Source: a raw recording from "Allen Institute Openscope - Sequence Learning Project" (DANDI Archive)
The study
Head-fixed mice on a running wheel passively watch three 2 s greyscale natural movie clips (A, B, C) while two-photon microscopy images four visual cortical areas at two depths each. Random-order sessions come before and after training sessions, in which A-B-C repeats for 50 min, then 20 min of random order. The collection was made to ask whether cortical neurons come to predict a learned sequence, and whether several areas do so.
This movie: one recording of many, not chosen for its content and possibly uneventful. Training session with no earlier one on record, 47 min in, repeats 470-480 of 500. Awake female mouse 686385, 158 days, Cux2-CreERT2;Camk2a-tTA;Ai93(TITL-GCaMP6f); posteromedial visual cortex (PM), 275 µm deep. GCaMP6f in upper-layer excitatory neurons brightens when a cell fires. Left: fluorescence, fixed contrast. Right: same field as dF/F against each pixel's median in this clip, 0% black to +69% white; flickering speckle is noise. Decreases are not shown. 142 frames over 59.26 s, about 0.42 s apart, each averaging 4 raw frames; motion-corrected by the authors, smoothed and shrunk; 1.21 µm per pixel. Clips run back to back: C from 0.8 s, A from 2.8 s, B from 4.8 s, each returning every 6 s. Running speed is 0 throughout.
Question: which cells, if any, brighten during the minute, when, and does their timing relate to the clips?

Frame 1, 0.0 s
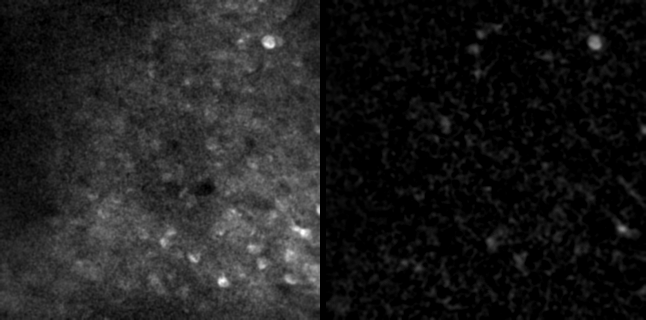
The tissue is a layer of excitatory neurons in the upper cortex of PM, a higher visual area that receives input from primary visual cortex. When such a neuron fires, calcium enters through voltage-gated channels and GCaMP6f brightens within tens to hundreds of milliseconds, then fades over roughly a second, so each frame reports recent spiking rather than single spikes. After 47 minutes of A-B-C repeats, the experiment can ask whether cells fire at a fixed point in the sequence. A cell locked to a clip should brighten every 6 s, whereas spontaneous or state-driven firing need not. The mouse is still, so running cannot explain changes.

Clip B is in its second half now, and activity is sparse. One isolated round soma stands clearly above its own median, and a second cell, within the brighter cluster, is raised along with a thin streak leading from it, probably a dendrite filling with calcium. A few neighbours are only faintly raised. Most other visible somata sit near baseline, including some that are bright in raw fluorescence, which may reflect high indicator content or sustained calcium. The dark gaps are probably blood vessels. One frame cannot link either active cell to clip B.

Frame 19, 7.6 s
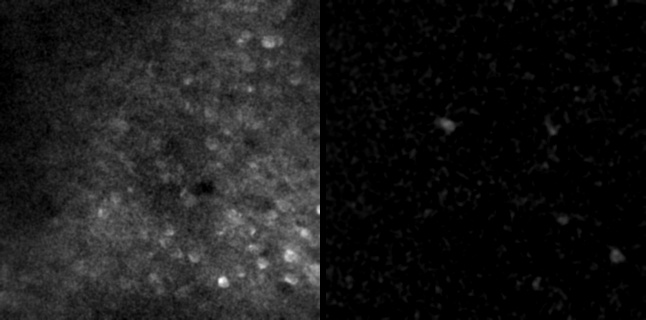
Firing stays sparse and passes between different neurons, but a few cells are worth following. Late in the opening B (0.4 s) a lower neuron and a soma nearby surge together, and both are quiet as C proceeds. A neuron in the bright cluster away from the dark vessel gap then fires strongly about 0.5 s into clip C (1.3 s), probably a burst because it exceeds the dF/F range. It is back near baseline by 2.5 s, rises again to about half that level 0.3 s into the next C (7.1 s) and is fading now. Two repeats of unequal size, at nearly the same point in C, fit weak clip locking, but also chance. Two adjacent low somata brighten faintly just after A hands over to B (5.0 s).

Another soma, in the dimmer tissue, starts rising 0.7 s into B (5.5 s), goes off-scale by 5.9 s and fades slowly until now. A narrow cell beside the dark gap lights weakly at the same time.

The isolated soma and streaked cell seen at first have decayed and are not raised late in the next B, which weakens a link to B.

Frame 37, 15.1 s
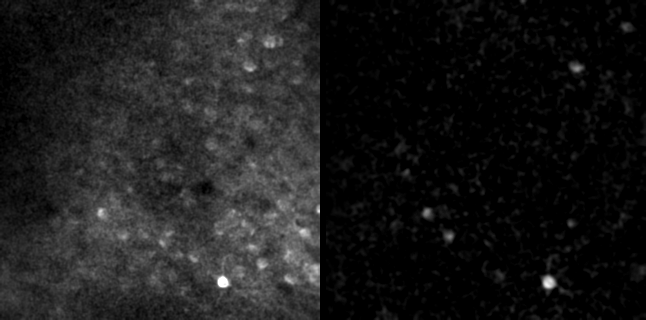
The cluster neuron that fired early in C has now been active in three successive C clips. It is at baseline 0.2 s before C, bright by 0.6 s and brightest 1.1 s into it (13.9 s), and dark again by 15.1 s. This strengthens the case for locking to C, though the responses range from moderate to off-scale, as is common for visual neurons in awake cortex. A soma between the gap and the cluster is faintly raised early in the same three C clips. Three repeats cannot separate a sensory response from one shaped by the learned order.

Other timings also begin to repeat. The two adjacent low somata brighten again just as B begins (10.9 s), as they did one cycle ago. The lower neuron that surged late in the first B surges again late in this one (12.2 s), though it skipped the B between. A soma at the edge of the dimmer tissue is raised as C gives way to A in every cycle so far (2.9, 9.2 and 13.9-15.1 s). The dim-tissue cell seen in the last B is not raised in this one, so its link weakens.

Separate cells flare in mid-A and mid-B, yet almost none do at 11.3 s. The very bright soma now surges 0.3 s into A, with a faint adjoining process, probably a dendrite sharing its calcium; it did not do so at the previous A onset.

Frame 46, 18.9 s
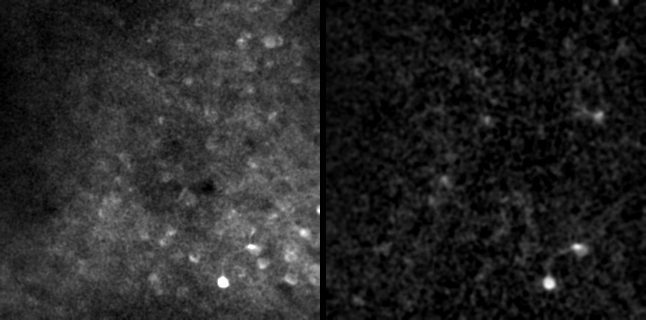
Several neurons fire together late in A, then activity thins through B. Two cells near the dark gap start rising 1.2 s into A and reach off-scale 0.4 s later, probably in bursts, with fainter neighbours. One is fading and one is dim by B's onset (16.8 s), so this is a brief wave. It could reflect a feature of A or shared cortical state; one repeat cannot tell. A crescent-shaped cell at the gap's edge loses about half its signal in 0.4 s, an ordinary rate for GCaMP6f. Another cell fires at 16.0 s and again 0.4 s into B.

The two adjacent low somata brighten once more as A hands over to B (16.8 s), their third handover in a row. They rise in the frame that straddles the handover, so the drive may come from the end of A rather than from B.

The very bright soma, back near its median by 16.0 s, surges again 0.1 s into C. Its last surge came early in A, and it stayed quiet at B's onset, which argues against locking to one clip. A cluster neuron lights with it, with a curved process, probably a dendrite, running between them; that neuron was also raised near the B-C boundary at 0.8 and 12.6 s. Both surges come too early to be clearly driven by C. The C-locked candidate awaits the rest of this clip.

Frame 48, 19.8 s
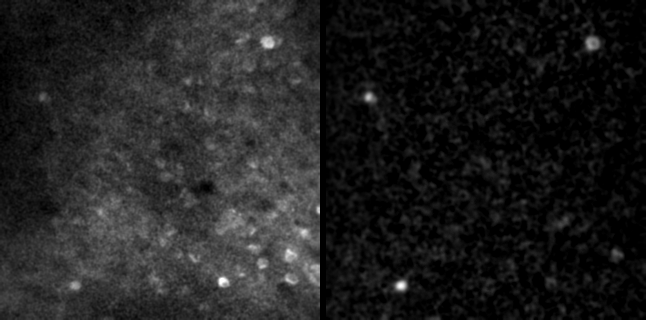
The cluster's C-locked candidate fires for a fourth successive C, though weakly. It rises to about a third above its median 0.5 s into the clip and is fading by 1.0 s, the same phase as before. The soma between the dark gap and the cluster brightens with it at 0.5 s, also for the fourth C running. Two neighbouring cells repeating at this point in four clips make a response to C, or to the B-C transition, more likely than chance.

The very bright soma, its partner and the curved process fall steeply by 19.3 s. The two somata keep about a third of their signal after one frame, which is within the usual range for cells in this layer, and GCaMP6f half-decay times of about 0.14-0.35 s are reported in mouse visual cortex (PMC4177405). Two cells that fired together and stopped explain this well enough.

By 1.0 s into C, three widely separated somata are newly bright: one in the dim tissue, one low in the field and one upper neuron. The last brightens as a ring, as expected when calcium-bound indicator fills the cytoplasm but not the nucleus. These fit mid-C responses or spontaneous firing.

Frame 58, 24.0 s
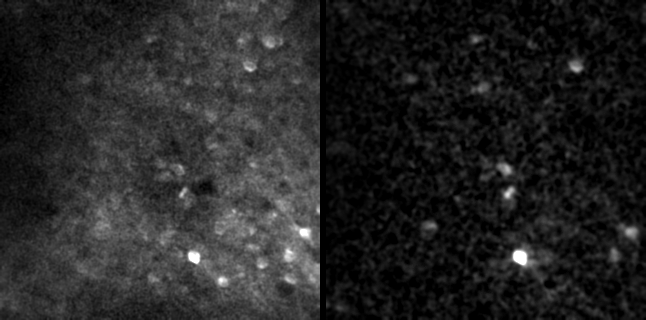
Activity keeps passing between small sets of neurons, and several of the repeating cells return on time. The upper neuron goes off-scale 1.4 s into C (20.2 s) and fades as A begins. A soma beside the dark gap starts rising late in C, peaks 0.2 s into A and largely fades by 21.9 s; because its rise precedes A, that clip cannot have triggered it. Nothing near the gap goes off-scale late in A, so the earlier wave there is not repeated. A soma at the upper field edge flares 1.1 s into A (21.9 s), close to the phase of its fainter rises in the first two A clips.

The brighter of the two low somata surges as A hands over to B (22.7-23.1 s), now in four handovers out of four. It already stands high in the frame starting about 0.1 s before B, which favours a drive from late A or the transition.

The cluster's C candidate instead fires 0.7 s into B (23.5 s), so it is not exclusive to C. By 24.0 s, 1.2 s into B, the lower neuron that surged late in B at 0.4 and 12.2 s is off-scale again, with scattered cells moderately raised. The faint general lift is probably neuropil activity.

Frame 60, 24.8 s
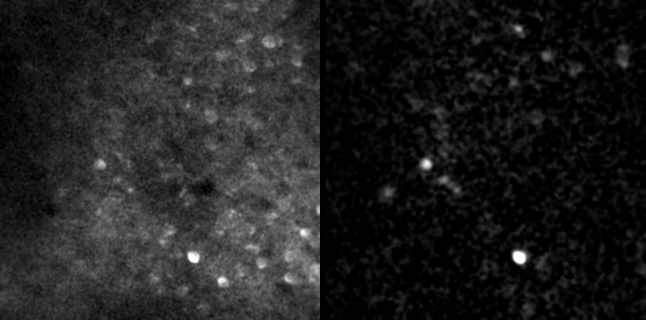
One lower neuron keeps its calcium high through late B while the rest of the active set turns over. Its soma stays off-scale from 24.0 to 24.8 s, with a slightly smaller footprint at the end. Firing probably continued past the first burst, or a large load is clearing slowly; the clipped scale hides which. This neuron has now surged in the second half of three of five B clips.

In the dim tissue, a soma that was dark 1.2 s into B rises at 24.4 s and is brighter at 24.8 s. Its rise precedes C, so C cannot have started it. It is a different cell, about 50 µm from the dim-tissue soma that fired in B at 5.9 s. Short, fainter segments nearby may be a dendrite or other cells.

The soma beside the dark gap fades over two frames and its narrow neighbour within one, both at rates the indicator allows. The C candidate cannot be judged yet, as C is only now beginning.

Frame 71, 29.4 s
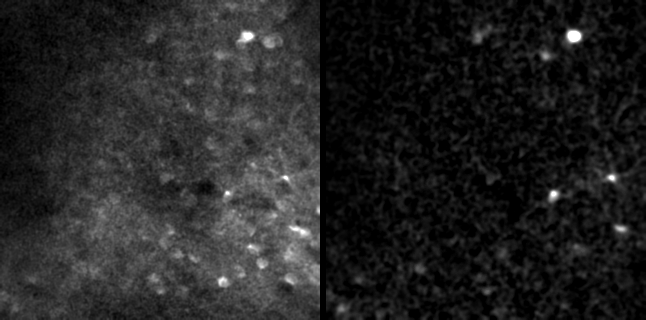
Firing turns over through C and A, and the cluster's C candidate misses a C clip for the first time. It stays near its median throughout, and the soma between the gap and the cluster rises only faintly. Instead, an upper neuron reaches off-scale 0.8 s into C, probably in a burst, then fades until early A, as expected for calcium clearance; it is not the upper neuron that fired mid-C in the last cycle. A second soma, toward the upper side, bursts 1.3 s into C. The long-active lower neuron slowly clears its calcium.

At A's onset, a cell with radiating processes, probably dendrites, brightens with a small soma near the gap. Both are dark at 27.7 and 28.6 s, yet reappear together 0.6 s into B, a point at which the first of them also fired at 5.5 s. The pair therefore does not follow one clip, though early B may be one of its drives.

The edge soma rises mildly in mid-A (27.7 s), as in most A clips so far, while the gap wave again does not recur. The low pair brightens just after B begins (29.0 s), the brighter soma reaching off-scale, for the fifth handover running. A different upper soma is off-scale from the same moment.

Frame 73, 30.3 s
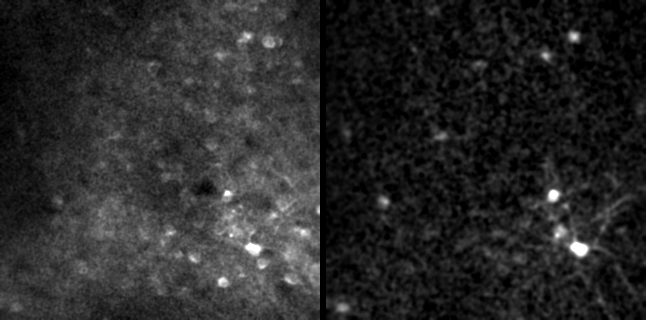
A lower-cluster neuron fires strongly late in B, probably in a burst. It is near its median 1.0 s into B and off-scale by 1.5 s, with fine processes radiating around it. These are probably its dendrites, filled with calcium as spikes spread back into them, though some could belong to neighbours. The rise comes 0.5 s before C, so C cannot have evoked it. The same soma was raised late in B or at C's onset in the first, third and fourth cycles (0.8, 12.6 and 18.9 s), so late B is becoming its likely phase, whether as a visual response or as anticipation of C.

The small soma beside the gap dips, then goes off-scale too, while a cell between them rises moderately. The gap soma's earlier partner fades over two frames to darkness, as does an elongated neighbour, so the first two cells are not reliably paired.

A dim-tissue soma also rises 1.5 s into B; it is a different cell from those lit in B at 5.9 and 24.4 s. The upper soma steadily clears its calcium. The lower neuron that was off-scale one B ago rises only weakly this time.

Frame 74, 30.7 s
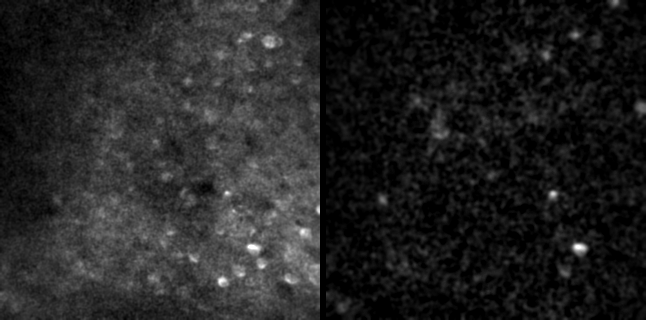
Firing subsides as B hands over to C, and no neuron starts a strong response at the boundary. The lower-cluster neuron falls from off-scale to a smaller bright core that still holds roughly three quarters of its signal, so its burst has probably ended with much calcium left to clear. The soma beside the gap drops to about half, and the moderately raised cell between them returns near its median. All the fine processes fade below the noise in the same 0.4 s. Thin dendrites have more membrane for their volume and can clear calcium faster than a soma, so this sequence fits the end of back-propagating spikes, and losses of this size are ordinary for GCaMP6f.

The late-B soma in dim tissue fades, while a soma just below the cluster neuron and one at the field's side edge rise modestly. C is only now starting, too soon to have driven either.

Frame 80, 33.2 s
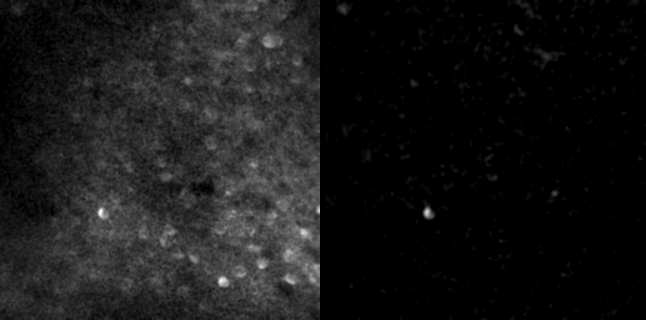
Different neurons take turns firing through C, and activity becomes very sparse as A begins. Two neighbouring upper neurons go off-scale 0.3 s into C, early enough for a visual response but also compatible with chance co-firing. They are mostly dim one frame later, within the indicator's decay rate. The cluster's C candidate is modestly raised in the same frame, about a quarter above its median, so it has now answered five of six C clips, with falling size. A low soma peaks 0.7 s into C and is gone by 1.6 s, and an upper soma goes off-scale at 1.1 s.

A soma on the far side of the dark gap from the cluster climbs from 0.7 s, stays strong to 1.6 s, then fades at A's onset, probably firing over several hundred milliseconds. The soma at the edge of the dim tissue is weakly raised mid-C, dips, then brightens at the C-A boundary and stays bright 0.4 s into A. It has done so at five of six such boundaries. Because it often rises before A, the end of C or the transition is the likelier drive.

The dimming by 33.2 s leaves the layer close to its quietest of the movie so far, which probably reflects low activity.

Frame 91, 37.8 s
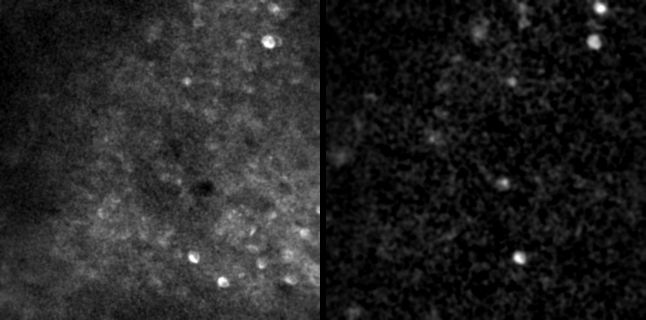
Strong firing builds through B after a sparse A, which ends with the side soma of the upper field bursting 1.7 s in. The edge soma is mildly raised in mid-A as usual, and the low pair brightens only faintly at B's onset. An upper neuron, only slightly raised as B begins, goes off-scale 0.5 s into B, probably in a burst, with faint processes beside it. It then declines to near its median by 37.0 s and rises again 1.0 s into C. It is a neighbour of the upper soma that burst early in the last B, not the same cell, so this is no repeat.

An elongated cluster cell peaks 0.9 s into B (35.7 s), its third mid-B rise in a row. The lower neuron that was off-scale in B at 24.0 s is off-scale again 1.3 s into this B, at the same phase, then decays and rises again 1.0 s into C. It has now been raised in the second half of five of seven B clips, which is good evidence that B drives it, though the C event shows it is not confined to B.

The persistently bright lower soma surges 0.2 s into C and three upper neighbours light briefly. The C candidate is silent in this C.

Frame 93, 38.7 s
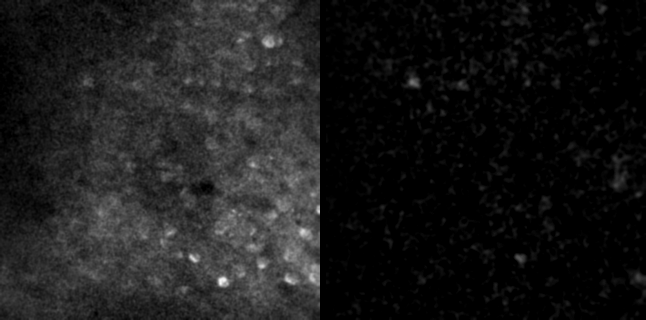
The mid-C firing ends and the layer is almost silent by 1.9 s into C, just before A. The two upper neurons lose calcium over two frames: one is largely faded at 1.4 s into C, while the other lingers slightly and then drops, a sequence that fits the end of brief firing. The lower neuron falls from strong to near its median within 0.4 s, then is very faintly raised again, a difference too small to count as new firing. Its second burst was therefore short.

Beside the dark gap, one soma goes dark as an adjacent one, a different cell, rises weakly and fades by the next frame. A dim-tissue soma rises modestly 1.9 s into C. A diffuse patch also rises near the side edge, perhaps neuropil. Weaker speckle across the whole field is consistent with quieter neuropil.

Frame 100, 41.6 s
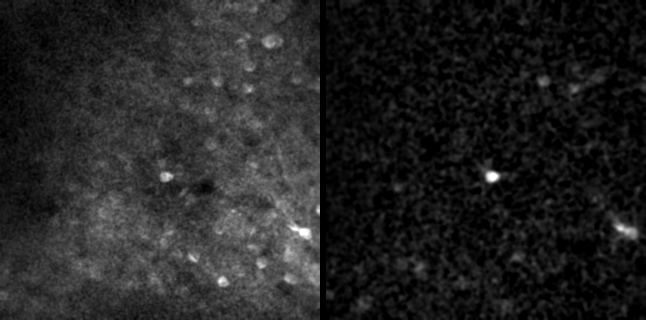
Firing stays sparse through A, then several neurons become strongly active early in B. The dim-tissue soma raised late in C loses its calcium by 0.7 s into A, when the layer is almost silent except for the edge soma's small mid-A rise. A different dim-tissue soma rises 1.1-1.5 s into A. At B's onset two other low somata are modestly raised, but the low pair that had brightened at every earlier handover stays dark, its first miss.

The soma beside the dark gap starts rising 0.4 s into B and is off-scale by 0.8 s, probably in a burst. This timing allows a visual response. It is the cell that climbed through C at 31.5-32.4 s, and it was weakly raised at this phase of the B before that, so B is at most one of its drives.

The elongated cluster cell rises 0.8 s into B for the fourth B running. The side-edge neuron next to it surges too, with a long thin process, probably a dendrite. The general lift in that frame comes without a matching displacement of the tissue, so it is probably neuropil activity.

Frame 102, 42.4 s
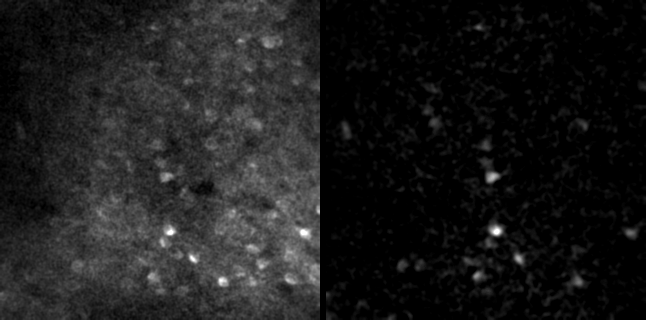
Firing spreads through the second half of B, with another lower neuron going off-scale as the early-B cells decline. The soma beside the dark gap stays off-scale to 1.2 s into B, then partly fades while two neighbours above it are weakly raised, consistent with calcium clearing after its burst. The side-edge neuron's soma is off-scale in the same frame with its thin process still lit, then fades at an ordinary rate. It was also raised mid-B at 18.1 and 24.0 s.

The lower neuron that was off-scale in B at 24.0 and 36.1 s brightens again at 1.2 s, the same phase, now in six of eight B clips. An upper soma brightens with it and is almost gone by 1.6 s. The neuron that goes off-scale at 1.6 s is a different lower cell; it rises 0.4 s before C, so C cannot have evoked it. It also surged 1.6 s into the first B, but has fired at other phases too, such as 1.2 s into A and 0.4 s into B. Several other low somata appear at once.

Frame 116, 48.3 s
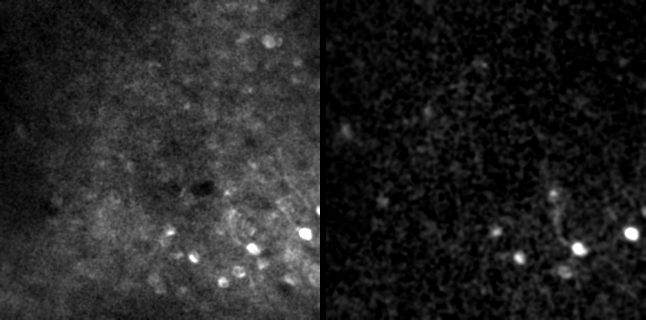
Firing turns over through C and A, then lower neurons that were active late in the previous B become active again late in this one. The lower neuron seen in most B clips peaks 1.1 s into B and is still bright at 1.5 s, its seventh response in nine B clips. The neighbour that was off-scale late in the last B is moderate, and it also fired 0.6 s into A. The side-edge soma repeats, rising by 0.7 s into B and staying off-scale from 1.1 s. The cluster neuron that burst with fine processes at 30.3 s bursts again at the same late-B phase, with a process, probably a dendrite, running toward the gap.

Earlier, an upper soma and the low pair fire 0.5 s into C, together with the soma between the gap and the cluster; the pair then resumes its usual timing at the next handover from A to B (47.1 s). The soma beside the gap fades, then surges again from 0.9 to 1.8 s into C, the clip in which it also climbed at 31.5-32.4 s. An upper side soma stays off-scale from 0.6 to 1.9 s into A, and another upper-middle soma joins it, while the edge soma rises 1.0 s into A as before.

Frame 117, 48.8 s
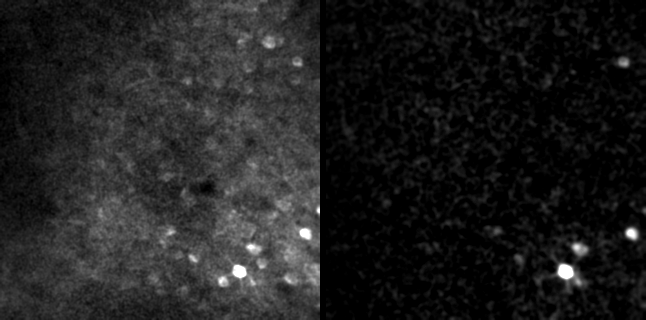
Firing passes to another lower neuron just as B gives way to C. Its soma was already raised 1.1 s into B, stood as a fainter ring at 1.5 s and is now off-scale with short processes radiating from it, probably basal dendrites filling with calcium during a burst. Because the rise began within B, and visual signals need time to reach PM, C is unlikely to have evoked it. Late-B drive, anticipation of C and spontaneous firing all remain possible. It is the soma just below the cluster neuron that burst at 30.3 and 48.3 s, and it was faintly raised after the first of those bursts too.

The cluster neuron itself falls to moderate and its long process fades. The two lower somata that returned with B fade to faint, so their repeat was brief. The side-edge soma stays off-scale, its firing or calcium outlasting theirs. An upper soma rises modestly. B therefore ends with a staggered sequence of lower neurons, each peaking a few hundred milliseconds after the last.

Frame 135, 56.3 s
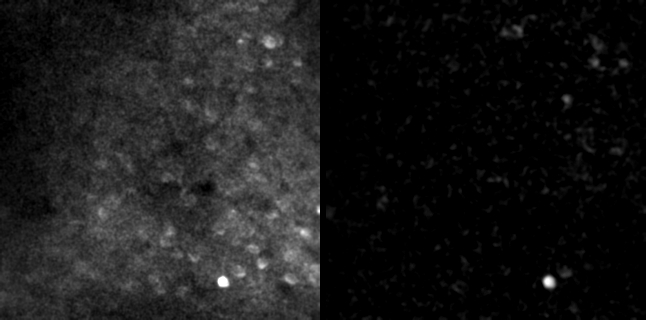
Firing passes from the late-B lower neurons to scattered single cells, while the handover cells keep their timing. The lower neuron that burst at C's onset keeps only a trace of calcium by 1.2 s into C, while the side-edge soma clears to moderate. The soma between the gap and the cluster rises 0.4 s into C, as in most C clips. Half a second into A, several separated somata rise together (upper, dim-tissue and beside the gap), then mostly fade by late A; that timing allows a visual response, but this set did not dominate earlier A clips. The edge soma follows in mid-A.

The low pair brightens again as B begins (53.0 s), its eighth handover out of nine. The elongated cluster cell rises faintly 1.0 s into B. The lower neuron and side-edge soma, however, stay near baseline through the second half of this B, so their late-B responses are frequent but unreliable.

An upper side soma goes off-scale 1.8 s into B and stays high 0.7 s into C. Its rise precedes C, and it burst earlier in late C and in different parts of A, so it has no fixed phase. The persistently bright lower soma surges from 1.1 s into C; its earlier surges fell early in A and at C's onset, so it follows no one clip.

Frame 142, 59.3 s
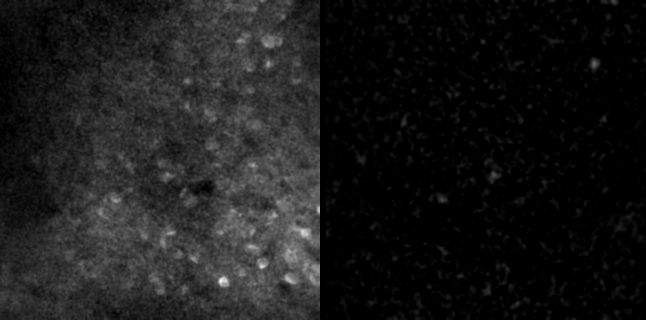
Firing passes between three neurons in the dim tissue as C gives way to A, then the layer falls almost silent early in B. The first is bright in the frame straddling A's onset. The second, the soma at the dim tissue's edge that lit at most earlier C-A boundaries, peaks 0.4 s into A. The third appears 0.4 s into A, goes off-scale by 1.2 s and clears by B, a timing that allows a visual response. An upper neuron stays off-scale from A's onset through most of the clip, probably firing repeatedly. The edge soma rises in mid-A, its ninth of ten A clips, and again as B begins. The brighter low soma rises faintly at that handover, its ninth of ten. The persistently bright soma loses its calcium at an ordinary rate.

Over the minute, many neurons brighten irregularly, but a minority keep time with the clips on most repeats: the low pair as A ends and B begins, the edge soma in mid-A, the soma between gap and cluster early in C, and one lower neuron in the second half of B (seven of ten B clips seen that far). None is perfectly reliable. Such timing shows that the clips help drive these cells; it cannot alone separate visual responses from learned sequence effects, because the order never varies.

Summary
Excitatory neurons in upper PM fire sparsely and in turn. Spikes admit calcium, GCaMP6f brightens, and clearance dims each cell within about a second. From 0 to 33 s, a cluster neuron fired early to mid-C in five of six C clips, with falling size and one firing in B (23.5 s), and was silent in the last four. A brief wave near the dark gap late in A (around 16 s) did not recur. A lower neuron surged in the second half of most B clips (0.4, 12.2, 24.0, 30.3, 36.1, 42.0, 47.9 s), and a neighbouring cluster neuron burst with fine processes late in B (30.3, 48.3 s). Two adjacent low somata brightened at nearly every handover from A to B. Many other cells flared at no fixed phase, and the layer was almost silent at 59.3 s. Because running speed was zero, changes in running cannot explain this turnover.

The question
Many neurons brighten, and a clear minority are timed to the clips. Of 157 bright spots, 37 had similar time courses across nine 6 s cycles (mean correlation above 0.3), against none or one when the same traces were cut at 5, 5.5, 6.5 or 7 s. The best cells are the brighter of the two low somata (nine of ten A-B handovers, missing 40.8 s), a soma at the upper edge (mid-A, nine of ten), a soma between the gap and the cluster (early C, eight of ten), the lower neuron (second half of B, seven of ten) and an elongated cluster cell (mid-B, seven of ten). Responses vary in size and none is perfect. The fixed order cannot separate clip responses from learned prediction. In a recording of the same field one day earlier with random order, the lower neuron's position brightened 0.8-1.7 s into most B clips (about nine of eleven) whatever came before, and the low soma's position rose at the end of A whatever came next. For these two, the clips themselves are probably sufficient, without a learned order.

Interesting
1. Somata brighten together with thin processes (30.3, 41.6, 48.3 s). Spikes may be carrying calcium back into dendrites. Confidence is moderate for dendrites but low for the mechanism. The processes can vanish within 0.4 s, which fast clearance in thin branches could explain; no field-wide displacement accompanied it, although a small depth change cannot be excluded. Faster volumetric imaging with a structural second marker would test this.

2. One low soma is bright in raw fluorescence throughout, yet it surged in early A (15.1 s), at C onset (18.9, 37.0 s) and in late C (55.9 s), following no one clip. It may combine high indicator content or raised resting calcium with intermittent firing. I am confident of the persistent brightness, not its cause. Targeted electrical recording, or a second marker reporting expression level, would test this.

3. The low pair rises in the frame that straddles the A-B handover. It could answer the last images of A or the abrupt change of scene, or anticipate B. The random-order recording favours the end of A. Frames of 0.4 s blur the onset; faster imaging, and sequences in which A is cut short or followed by grey, would separate these.

